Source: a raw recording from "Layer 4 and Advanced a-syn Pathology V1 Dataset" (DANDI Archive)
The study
Alpha-synuclein preformed fibrils, which seed Lewy-like aggregates, were injected into mouse primary visual cortex (V1), and neuronal calcium was imaged there in vivo in the following months. The file does not say whether this mouse got fibrils or was a control.

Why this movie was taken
It is one of many runs collected to follow layer 4 activity 3-6 months after injection; this one is at 6 months. The mouse is Scnn1a-Cre:GCaMP8s, live, under two-photon imaging. GCaMP8s is targeted mainly to layer 4 excitatory neurons and brightens when they fire; it does not label aggregates. The run is labelled DG, read as drifting gratings; stimulus times are not stored. Left: fluorescence. Right: rise above baseline (dF/F against each pixel's 30th percentile in the clip), black 0% to white +114%; fine speckle is noise and embossed edges are tissue motion. Raw rate 10 Hz, 4 frames averaged, so 0.4 s per frame; 150 frames, 0-59.6 s, an excerpt (raw frames 80-679 of 1500). Frames were rigidly aligned and smoothed; bleaching was not corrected. Contrast is fixed within this movie; scale is not recorded; orientation may be rotated or mirrored.

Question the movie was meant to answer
Which labelled cells in this V1 field change in fluorescence during the run, when, and are the changes shared between cells?

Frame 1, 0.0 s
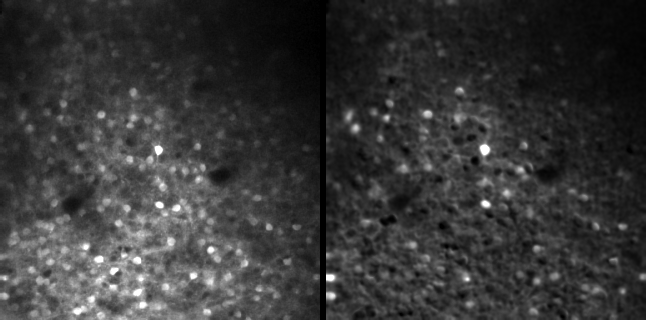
Layer 4 excitatory neurons are the main cortical targets of visual thalamic input in V1, and they pass that drive to each other and to the upper layers. When one fires, calcium enters through voltage-gated channels and binds GCaMP8s. The sensor brightens within milliseconds and fades over a few hundred, so each 0.4 s frame blurs single spikes but captures bursts. Drifting gratings normally recruit scattered subsets of cells, because mouse V1 neurons with different orientation preferences are intermixed. The run asks whether these cells respond separately or together; aggregates are not labelled, and this mouse's treatment is unknown.

At this moment the whole network is raised, with sparse strong firing on top. The haze of labelled dendrites and axons stands about 30% above its clip baseline, and labelled somata rise with it, partly because neuropil light spills into them. Only a minority stand well above that haze: most strongly one mid-field neuron, another soma nearby, and several cells near the field's edge. Small dark spots in the dF/F map are not cells below baseline; labelled somata and unlabelled gaps alike, they simply rise less than the haze, and motion sharpens them. A bright resting soma need not be firing, since expression and focus also set brightness. The raised neuropil could be diffuse activity or early, uncorrected bleaching. The two large dark gaps are probably blood vessels. The dimmer side of the field may have fewer labelled cells or lie out of focus.

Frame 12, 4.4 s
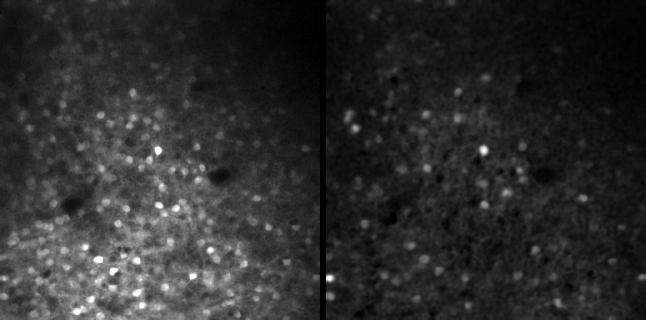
The layer 4 network's shared signal drops late in this interval, while a few neurons stay active. The haze of dendrites and axons remains 30% or more above baseline through 3.6 s, then falls across most of the field to about 20% by 4.4 s. That is too abrupt for bleaching, which I had suggested, and fits fading diffuse synaptic and spiking activity. The embossed edges, strong until about 2.8 s, are also nearly gone, so the animal probably moved and then settled. Locomotion raises layer 4 and layer 2/3 responses during visual stimulation in other mice (PMC5030095), but a shift in focus could also contribute here.

Individual somata keep their own timing. The brightest mid-field neuron stays well above baseline throughout, suggesting repeated firing, since one GCaMP8s transient would have faded. The soma below it also holds a raised signal through 3.6 s and weakens by 4.0-4.4 s, along with the haze, whereas one of the pair near the field's edge peaks around 2.4-2.8 s. Many small dark spots now blend into the dimmer neuropil, so some of their contrast came from the raised haze and motion.

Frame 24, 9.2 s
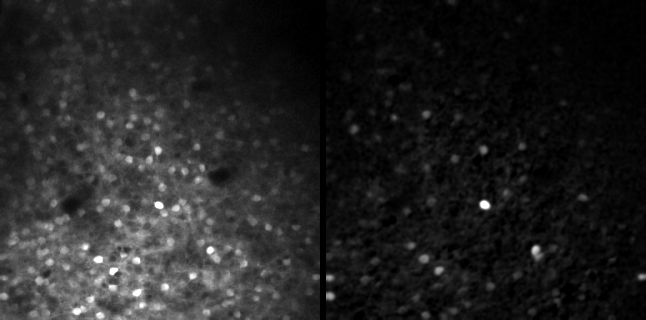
A second layer 4 neuron joins the first in strong firing and then outlasts it, while the shared signal partly recovers and then falls away. The soma below the long-active mid-field neuron jumps between 4.4 and 5.2 s and is still at the top of the display range at 9.2 s. GCaMP8s fades much faster than that, so this cell is probably firing repeatedly. The upper neuron stays high through 7.6 s, overlapping it for more than two seconds, then drops by 8.4 s. A change in the stimulus could favour one cell over the other, but without stimulus times that is a guess.

A third soma, further down, steps up in the same 5.2 s frame and strengthens at 7.6 s into a two-lobed signal, perhaps two touching cells. Other cells peak separately: one lower soma near 6.0 s, another near 8.4 s. The neuropil rises again at 5.2 s but not to its starting level. It stays raised while motion edges return at 6.8-7.6 s, then is near baseline by 9.2 s. The lower neuron's persistence through that fall argues against a purely field-wide cause.

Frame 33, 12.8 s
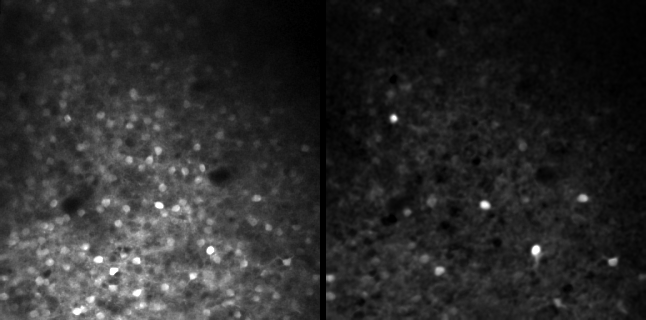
Several widely spaced layer 4 neurons fire together at the end of this interval, after a quiet spell in which the network's diffuse signal had rebuilt. The neuropil is lowest at 10.0 s, about at its clip baseline, rises by 11.2 s and stays modestly raised. Motion edges are weak by then, so renewed synaptic and spiking activity is more likely than movement alone. Many cell-sized spots stay dark against it, so the rise does not recruit every cell strongly.

Between 12.0 and 12.8 s, an upper soma and two toward one side brighten sharply, and the two-lobed source strengthens. This near-synchrony among scattered cells suggests shared drive, perhaps a new grating, though coincidence remains possible. The second lobe now tapers into a thin process, so it is probably this neuron's dendrite rather than the touching cell I suggested. The long-active mid-field neuron stays high with slight decline, consistent with continued firing, while the one above it returns to near baseline by about 11.6 s.

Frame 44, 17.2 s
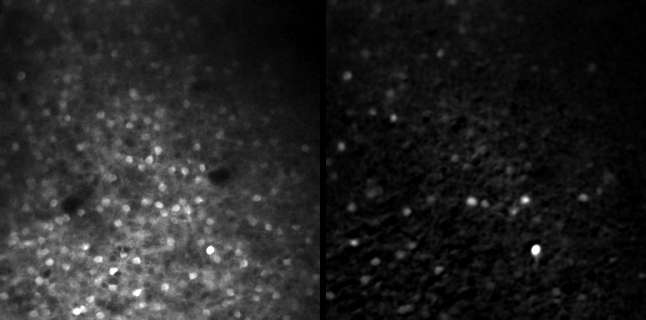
The layer 4 network adds a new set of neurons to the 12.8 s group, then quietens. The earlier upper soma starts to weaken at 14.4 s and lingers at about half its peak through 16.8 s, while one at the side is fading by 15.2 s. Beside the mid-field neuron, a neighbour emerges at 13.6 s, matches it by 14.4 s and exceeds it by 15.2 s. Such opposite changes in adjacent cells fit intermixed tuning, though the stimulus is unknown.

Several somata toward one edge rise together from about 13.6 s and peak near 15.2 s, suggesting shared input. They then fade over more than a second, slower than one GCaMP8s transient, so firing probably tapers off.

The neuropil is highest around 13.6-15.2 s, dips at 15.6-16.0 s, partly recovers amid strong motion edges at 16.8 s and drops by about half at 17.2 s. Movement and haze therefore do not simply track each other here. Yet another mid-field soma peaks at 16.8 s and the two-lobed neuron's soma stays at the display ceiling, so the decline is not uniform.

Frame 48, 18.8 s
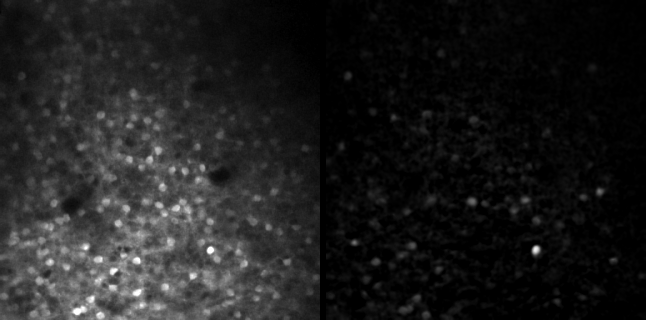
The layer 4 network falls into its quietest spell so far, then begins a weak, patchy recovery. Its neuropil signal sinks to baseline or below across almost the whole field by 18.4 s and returns faintly at 18.8 s. Motion edges fade over the same period, so the tissue settles as the haze keeps falling. That makes a movement-related focus shift a less likely full explanation than a pause in shared synaptic and spiking activity, perhaps from lower arousal or a gap between stimuli.

The mid-field somata that were bright at 17.2 s decline at different rates: the most recently activated one loses most of its signal by 18.4 s, while another fades more slowly and still stands out at 18.8 s. The two-lobed neuron remains strongest, though its soma and tapered process are dimming, so its firing is probably easing. A soma toward one side brightens at 18.8 s, and two upper cells rise weakly from 18.4 s, too few to suggest a network-wide event.

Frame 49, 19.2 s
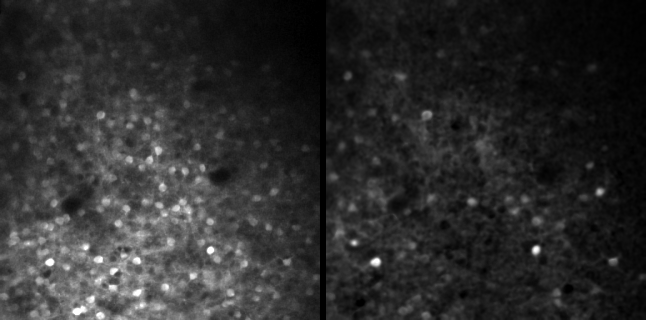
The layer 4 network comes out of its quiet spell abruptly, with diffuse activity and a few neurons rising together within one 0.4 s frame. The neuropil brightens by about 15% across most of the field without strong motion edges, so a burst of shared synaptic and spiking activity is more likely than movement. Stray light is unlikely, since added light would lift every region equally, whereas the densely labelled tissue gains over ten times more fluorescence than the dim corner. The vessels brighten in proportion too, which shows that out-of-focus tissue light fills them rather than that they stay dark. The weak recovery at 18.8 s may have been this pulse's leading edge.

Recruitment of somata is selective. One lower soma jumps from modestly raised to the display ceiling, probably a burst of spikes; its neighbour and an upper soma also rise. The two-lobed neuron stays bright, the mid-field soma gains little beyond the haze, and scattered cell-sized spots rise only about half as much as their surroundings, so the whole image was not simply scaled up. Shared drive reaching differently tuned cells, perhaps a grating onset, would fit, but so would an arousal change.

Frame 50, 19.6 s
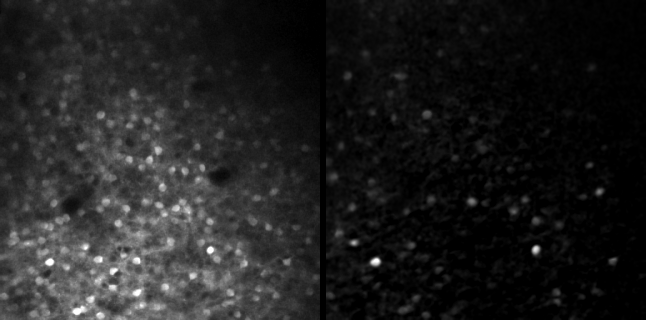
The layer 4 network's diffuse signal collapses within a single 0.4 s frame, so the rise at 19.2 s was a brief pulse; I was too quick to read it as the end of the quiet spell. The neuropil falls close to baseline across the field, with a faint residue toward the upper side. GCaMP8s can lose much of a brief response in this time, so a short volley of synaptic and spiking activity is plausible. Weak streaky motion edges appear, however, and a small focus shift could have deepened the drop.

Single neurons outlast the haze. The recently recruited lower soma stays at the display ceiling and the two-lobed neuron remains strong, while the mid-field soma changes little. These cells are probably still firing, though saturation can hide partial decay in the brightest. The lower soma's neighbour, the upper soma and a cell toward one side dim, suggesting their responses were briefer, although part of their loss is the haze leaving them.

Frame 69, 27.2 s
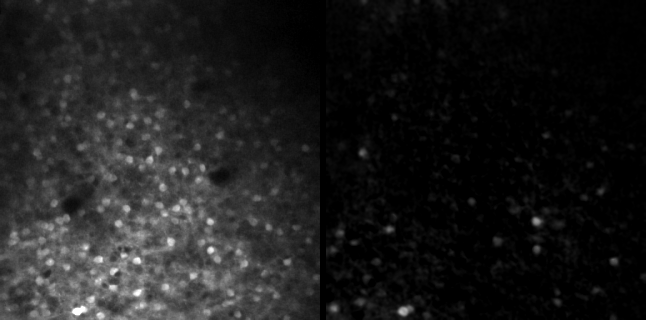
The layer 4 network alternates between brief diffuse surges and sparse firing, so the pulse at 19.2 s was not isolated. The neuropil rises widely at 20.8-21.2 and 24.4-24.8 s and is near baseline again by 22.0 and 25.2 s. Motion edges are weak and many cell-sized spots rise less than the haze, which favours shared synaptic and spiking activity over focus shifts. The two surges are just under 4 s apart. Three other grating-labelled runs of this dataset surge every 4.0 s and two spontaneous runs do not, so a stimulus cycle is a plausible pacemaker; the 19.2 s pulse does not fit that spacing.

Several scattered somata switch on together at about 21.2 s, which again suggests shared drive. The two strongest somata at 19.6 s decline, but separately: one fades into the background by 24.8 s, while the other partly recovers then and weakens by 26.0 s. The latter's neighbour is bright at 22.0-23.2 s, dims by 26.0 s and brightens again at 27.2 s, when the haze is low. Two somata near the lower edge also brighten at 22.0 and 27.2 s, so these distant cells may share an input, perhaps a recurring stimulus feature. A different upper soma brightens with the second surge.

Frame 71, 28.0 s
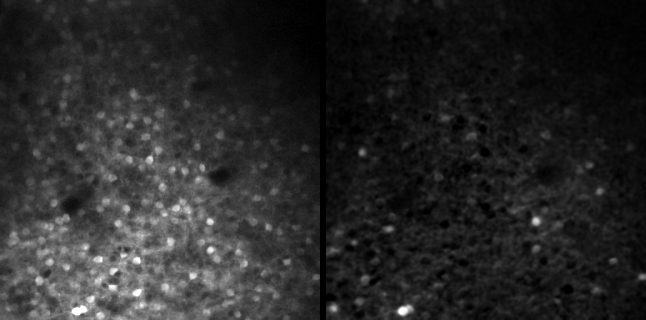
The layer 4 network begins another diffuse rise, and its most active neurons strengthen with it. The neuropil lifts from near baseline at 27.2 s through 27.6 s to about 14% above it at 28.0 s, slower and fainter than the pulse at 19.2 s. This third rise again follows the last by just under 4 s, which strengthens the case for a stimulus-paced cycle. Ring-like motion edges around somata at 27.6 s suggest slight movement, so shared synaptic and spiking activity may be only part of the cause.

Many cell-sized spots look dark against this haze, but they are not losing signal: nearly all labelled somata brighten, by about 10% against 12% in the neuropil. A focus shift that dims cell bodies is therefore not needed. Some of the somatic gain is neuropil light, so most cells could still be quiet.

The strong mid-field soma and the lower-edge pair climb further, the pair to the display ceiling, which the weak haze cannot explain, so they are probably firing harder. One cell at the side of the field brightens clearly by 28.0 s, so individual neurons still change separately.

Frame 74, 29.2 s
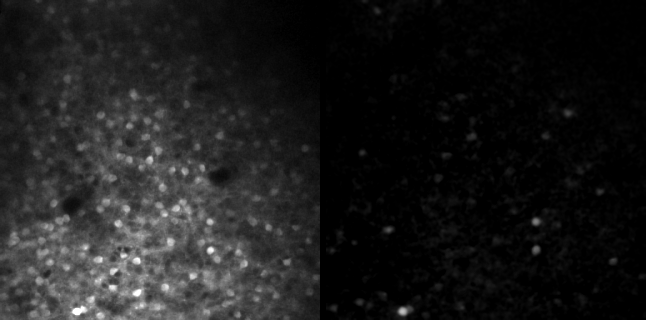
The layer 4 network ends its weak diffuse surge, while a few neurons keep firing on separate schedules. The neuropil holds its modest rise through 28.4 s, thins at 28.8 s and is near baseline almost everywhere by 29.2 s. Motion edges at 28.4 s leave a focus shift possible, but they weaken before the final drop, so fading shared synaptic and spiking activity is more likely. Most dark somata vanish only because the haze around them has gone; they need not have become active.

In the mid-field, the strong soma declines steadily while the one below it brightens by 28.8 s and then nearly matches it at 29.2 s. The lower cell holding up against a falling haze points to its own spikes rather than neuropil contamination. Another soma toward the upper side emerges by 28.8 s and persists. Of the lower-edge pair, one stays bright while its partner fades, so any shared input does not keep them locked together.

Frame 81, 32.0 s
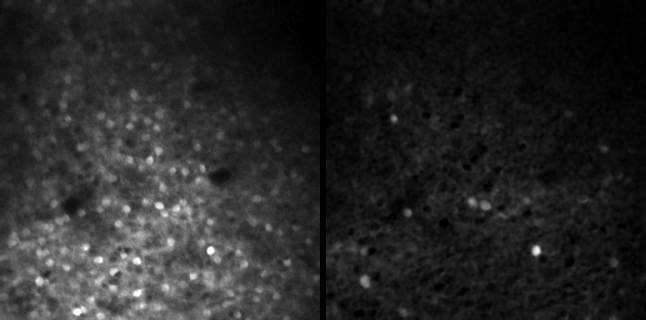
The layer 4 network falls nearly silent and then restarts with a largely different set of active neurons. The neuropil sinks below baseline almost everywhere by 29.6-30.0 s, while the mid-field pair and a lower-edge soma remain raised. It lifts across the field at 30.4 s, drops back at 30.8 s and surges again at 32.0 s, consistent with renewed shared synaptic and spiking activity; the 32.0 s surge comes 4 s after the one at 28.0 s. Many cell-sized spots look dark against the haze, but labelled somata do not dim as it appears: all of them brighten at 30.4 s, by about 12% against 17% in the neuropil. A focus shift that trades cell bodies for neuropil is thus unlikely.

Between 30.4 and 31.2 s, two adjacent mid-field somata, another beside a vessel and one near the lower edge brighten, then stay raised through 32.0 s. Their shared onset suggests common drive, possibly a new grating. The lower of the earlier mid-field pair dims, rebounds by 31.2 s and comes close to the display ceiling at 31.6 s, probably with a burst of spikes, while its upper partner sinks toward the haze. The bright lower-edge pair also fades.

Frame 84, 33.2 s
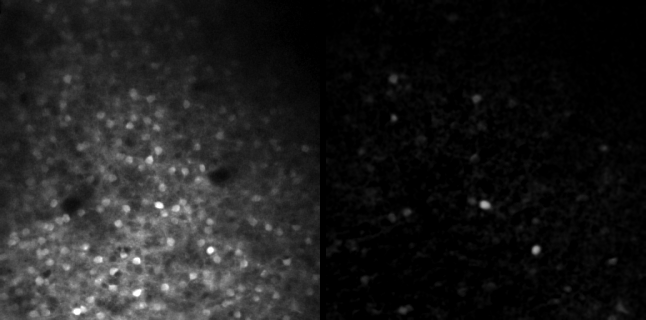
The group of layer 4 neurons that came on together around 31 s now separates, as the network's diffuse signal drains away. One of the two adjacent mid-field somata climbs to its brightest at 32.8 s and eases only slightly by 33.2 s, while its immediate neighbour fades steadily. The cell beside the vessel weakens too, and the one near the lower edge loses most of its signal by 32.8 s. Common drive may have started these cells, but probably only the brightening one kept spiking strongly, perhaps because of differences in tuning or adaptation.

The neuropil falls to near baseline almost everywhere between 32.8 and 33.2 s. Motion edges are strong at 32.4-32.8 s and vanish with the haze, so tissue settling may add to a real drop in shared synaptic and spiking activity. The lower mid-field soma dims from the display ceiling but stays well raised through that drop, consistent with continued, weaker firing. Two upper somata stand out by 33.2 s, though the darker surround helps reveal them.

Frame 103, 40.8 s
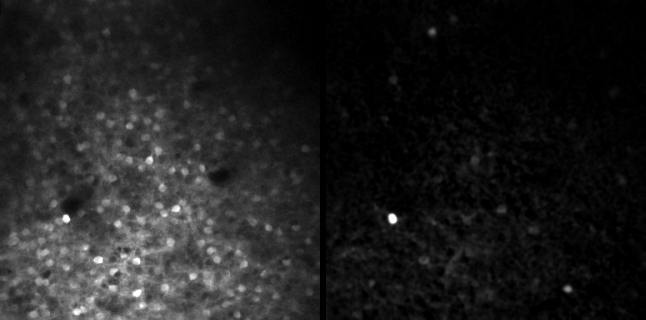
The layer 4 network spends most of this interval nearly silent, while one neuron beside a vessel builds up strong, prolonged firing. The neuropil is near or below baseline by 34.4-35.6 s, lifts weakly with motion edges at 36.4-36.8 s, and is lowest at 38.0 and 39.2 s. The vessel-side soma, faint at 34.4 s, has climbed near the display ceiling by 38.4 s, where it remains with small dips through 40.8 s. GCaMP8s fades too fast for one early burst to explain this, so spiking probably increased and then continued. Its rise against a silent surround argues against neuropil contamination.

The two strong mid-field somata of 33.2 s fade almost in parallel, both close to the background by 36.8 s. One lower-edge soma and one far upper soma turn on by 34.4 and 35.6 s respectively and persist, whereas the latter's neighbour brightens only briefly, around 36.4-36.8 s.

Diffuse activity returns weakly at 39.6 s, first in the densely labelled region, and spreads to peak at 40.4 s without recruiting many somata strongly. The lifts at 36.4 and 40.4 s are 4 s apart, so even in this quiet spell a weak common cycle, probably paced by the stimulus, persists.

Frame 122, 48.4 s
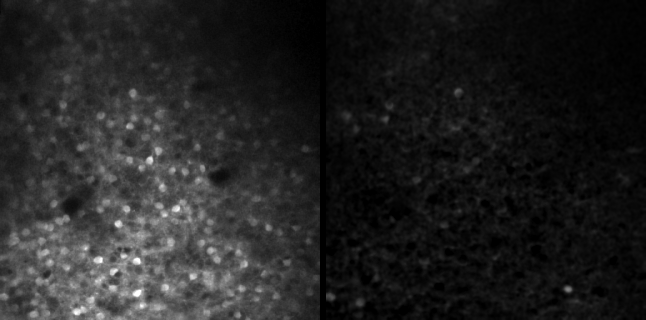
The layer 4 network stays mostly quiet as the vessel-side neuron's long firing episode winds down and the lower-edge neuron reaches its peak. The vessel-side soma falls from the display ceiling at 40.8 s to a moderate level by 44.8 s and is lost in the surround by 48.4 s. This is much slower than a normal GCaMP8s decay, so its spiking probably tapers off, though slow calcium clearance after heavy firing could add to the tail.

The lower-edge soma, active since about 34 s, more than doubles between 41.6 and 42.4 s, its strongest signal so far, while its neighbours stay dark. It then falls to a minimum at 46.0 s, recovers by 47.6 s and still stands out at 48.4 s, so it probably fires in repeated bursts. The far upper soma nearly vanishes by 46.0 s. These different courses argue against a common switch-off.

The neuropil is below baseline at 41.6-42.0 and 45.2-46.4 s, but a brief haze crosses the field at 44.4 s and another builds from 48.0 s. Both fall on the 4 s spacing of the earlier surges, which suggests that the network is still being driven. They recruit few somata: only one upper soma and a few side cells emerge at 48.0-48.4 s. Streaky motion edges at 44.8 and 47.2 s bring little recruitment either.

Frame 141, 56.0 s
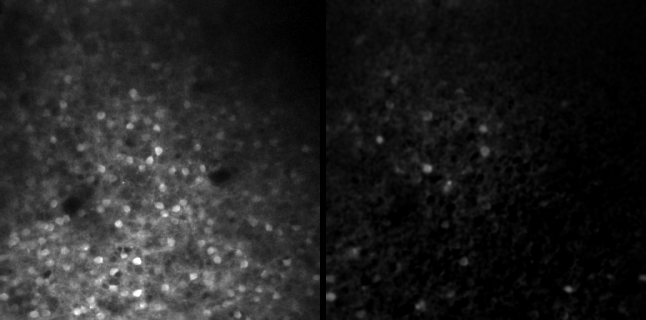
The layer 4 network drops back into near silence, keeps a few neurons firing through it, then restarts with a partly different set. The neuropil is below baseline almost everywhere at 49.6, 50.8 and 53.6 s, with only a faint lift around 52 s, yet two upper mid-field somata brighten by 49.2-49.6 s and remain visible at 53.6 s. Their signals against a silent surround point to their own spikes, perhaps from a shared input. They part later: one is lost in the haze by 56.0 s, while the other strengthens to its highest level yet at 54.8-55.6 s before easing. A lower soma flares alone in a single frame at 53.6 s and is mostly gone by the next, probably a brief burst.

Diffuse signal returns by 54.8 s with strong motion edges and peaks at 55.6 s. By 56.0 s those edges have eased, but haze persists toward the upper side and several somata around it newly stand out, so renewed synaptic and spiking activity is likely, possibly with arousal. The uneven haze could also reflect a tilted focus shift. The lower-edge soma dips to a minimum near 54.0 s and recovers by 55.6 s, so its long episode probably consists of repeated, variable firing.

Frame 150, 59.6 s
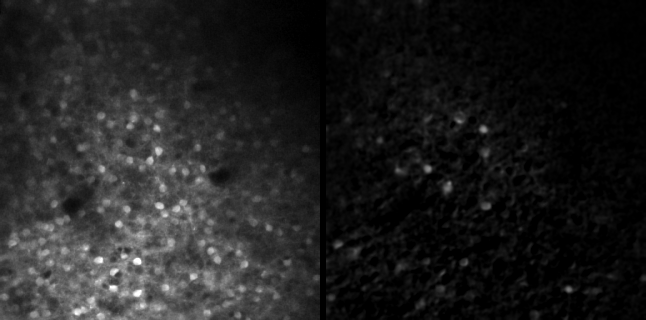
The layer 4 network falls nearly silent, then brings back several neurons active at 56.0 s and adds others. The neuropil drains below baseline by 57.6 s, while one mid-field soma stays raised, probably still spiking. By 58.4 s the haze surges, the upper pair strengthens again, and other mid-field somata and cells toward one side join. Among them is the lower mid-field neuron that was strong in the first 15 s and again near 33 s, and more weakly the one above it that dominated at 0.0 s. This common onset suggests shared drive, perhaps a grating or arousal.

At 59.2 s the haze has gone but most of these somata remain raised, so neuropil contamination cannot explain them. The haze returns by 59.6 s with streaky motion edges; swings this fast could reflect both synaptic activity and focus shifts. One side soma bright at 56.0 s stays weak, so recruitment is selective.

Across the clip, strong firing thins out while brief surges continue, since about 20 s mostly near 4 s apart. That spacing points to the stimulus cycle, although the 58.4 s surge falls between beats. Cells still follow their own time courses, and without the grating identities or known treatment they cannot be tied to tuning or alpha-synuclein pathology.

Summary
Layer 4 excitatory neurons receive thalamic visual input and share it through recurrent connections. Spikes admit calcium, which brightens GCaMP8s. Over this clip the population winds down from a strongly raised state into sparse firing, while brief, widespread neuropil surges continue on top of the decline.

Diffuse signal starts about 30-37% above baseline, falls to baseline by 10.0 s, rebuilds to about 25% by 14.8 s and drops again by 18.4 s. Bleaching alone cannot rebound, though it may add to the slow trend. Somata standing at least 30% above their neuropil fall from about 11 per frame in the first 10 s to 2 in the last 20 s. A pulse at 19.2 s collapses within 0.4 s. From about 20 s, surges recur mostly near 4 s apart: 21, 24.6, 28, 32, 36.4, 40.4, 44.4 and 48.4 s. Lulls come between them.

Individual cells keep their own timing. A mid-field neuron dominates at 0.0 s, the two-lobed neuron at 17.2 s, a vessel-side neuron from about 37 to 43 s, and a lower-edge neuron peaks at 42.4 s. Such long signals probably reflect repeated spiking. Several onsets are grouped, but decays usually diverge.

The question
A minority of labelled somata change strongly, about 64 of 321 sites, at different times: compare 0.0, 17.2, 27.2 and 33.2 s. Some changes are shared: scattered somata rise together at 12.4-12.8, 13.6-14.0, 21.2, 30.4-31.2 and 58.4 s. The most shared is the neuropil's 4 s cycle, which also appears in three other grating-labelled runs of this dataset but in neither of two spontaneous runs, so it is probably driven by the stimulus cycle. Others are private: the vessel-side cell climbs against a silent surround, and adjacent mid-field cells diverge at 32.8-33.2 s.

During surges nearly all labelled somata brighten, slightly less than the neuropil, so a focus shift is unlikely to be their main cause; spill of neuropil light into somata still inflates sharing. Without grating identities or treatment, neither tuning nor a fibril effect can be judged.

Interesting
1. The same neurons return after long gaps. The soma below the brightest mid-field cell is strong at 0.0-15 s, at 33 s and again, weakly, at 58.4 s; the two-lobed neuron is bright at 17.2 and 32 s. This could mean a preferred stimulus recurred, or that these cells are unusually excitable. Recurrence is fairly certain, its cause is not. Align traces to grating direction and compare with blank-screen runs.

2. Some somata stay bright in raw fluorescence at 17.2, 27.2, 33.2 and 59.6 s with little dF/F, notably near the lower edge. High expression is likeliest; steady firing or raised resting calcium is possible, and the percentile baseline would hide either. Confidence is low. Test with a calcium-independent red marker, longer recordings and later aggregate staining.

3. Late surges keep the 4 s beat while strongly recruiting few somata, as at 39.6-40.8 s. Neuropil in mouse V1 layer 2/3 also responds to gratings more reliably than somata and fluctuates coherently over at least 200 µm (PMC5519560), so subthreshold input or out-of-plane processes may carry the beat while somatic firing adapts. Confidence is moderate for the beat, low for the source. Test with stored stimulus times, volumetric imaging, and locomotion and pupil recording.

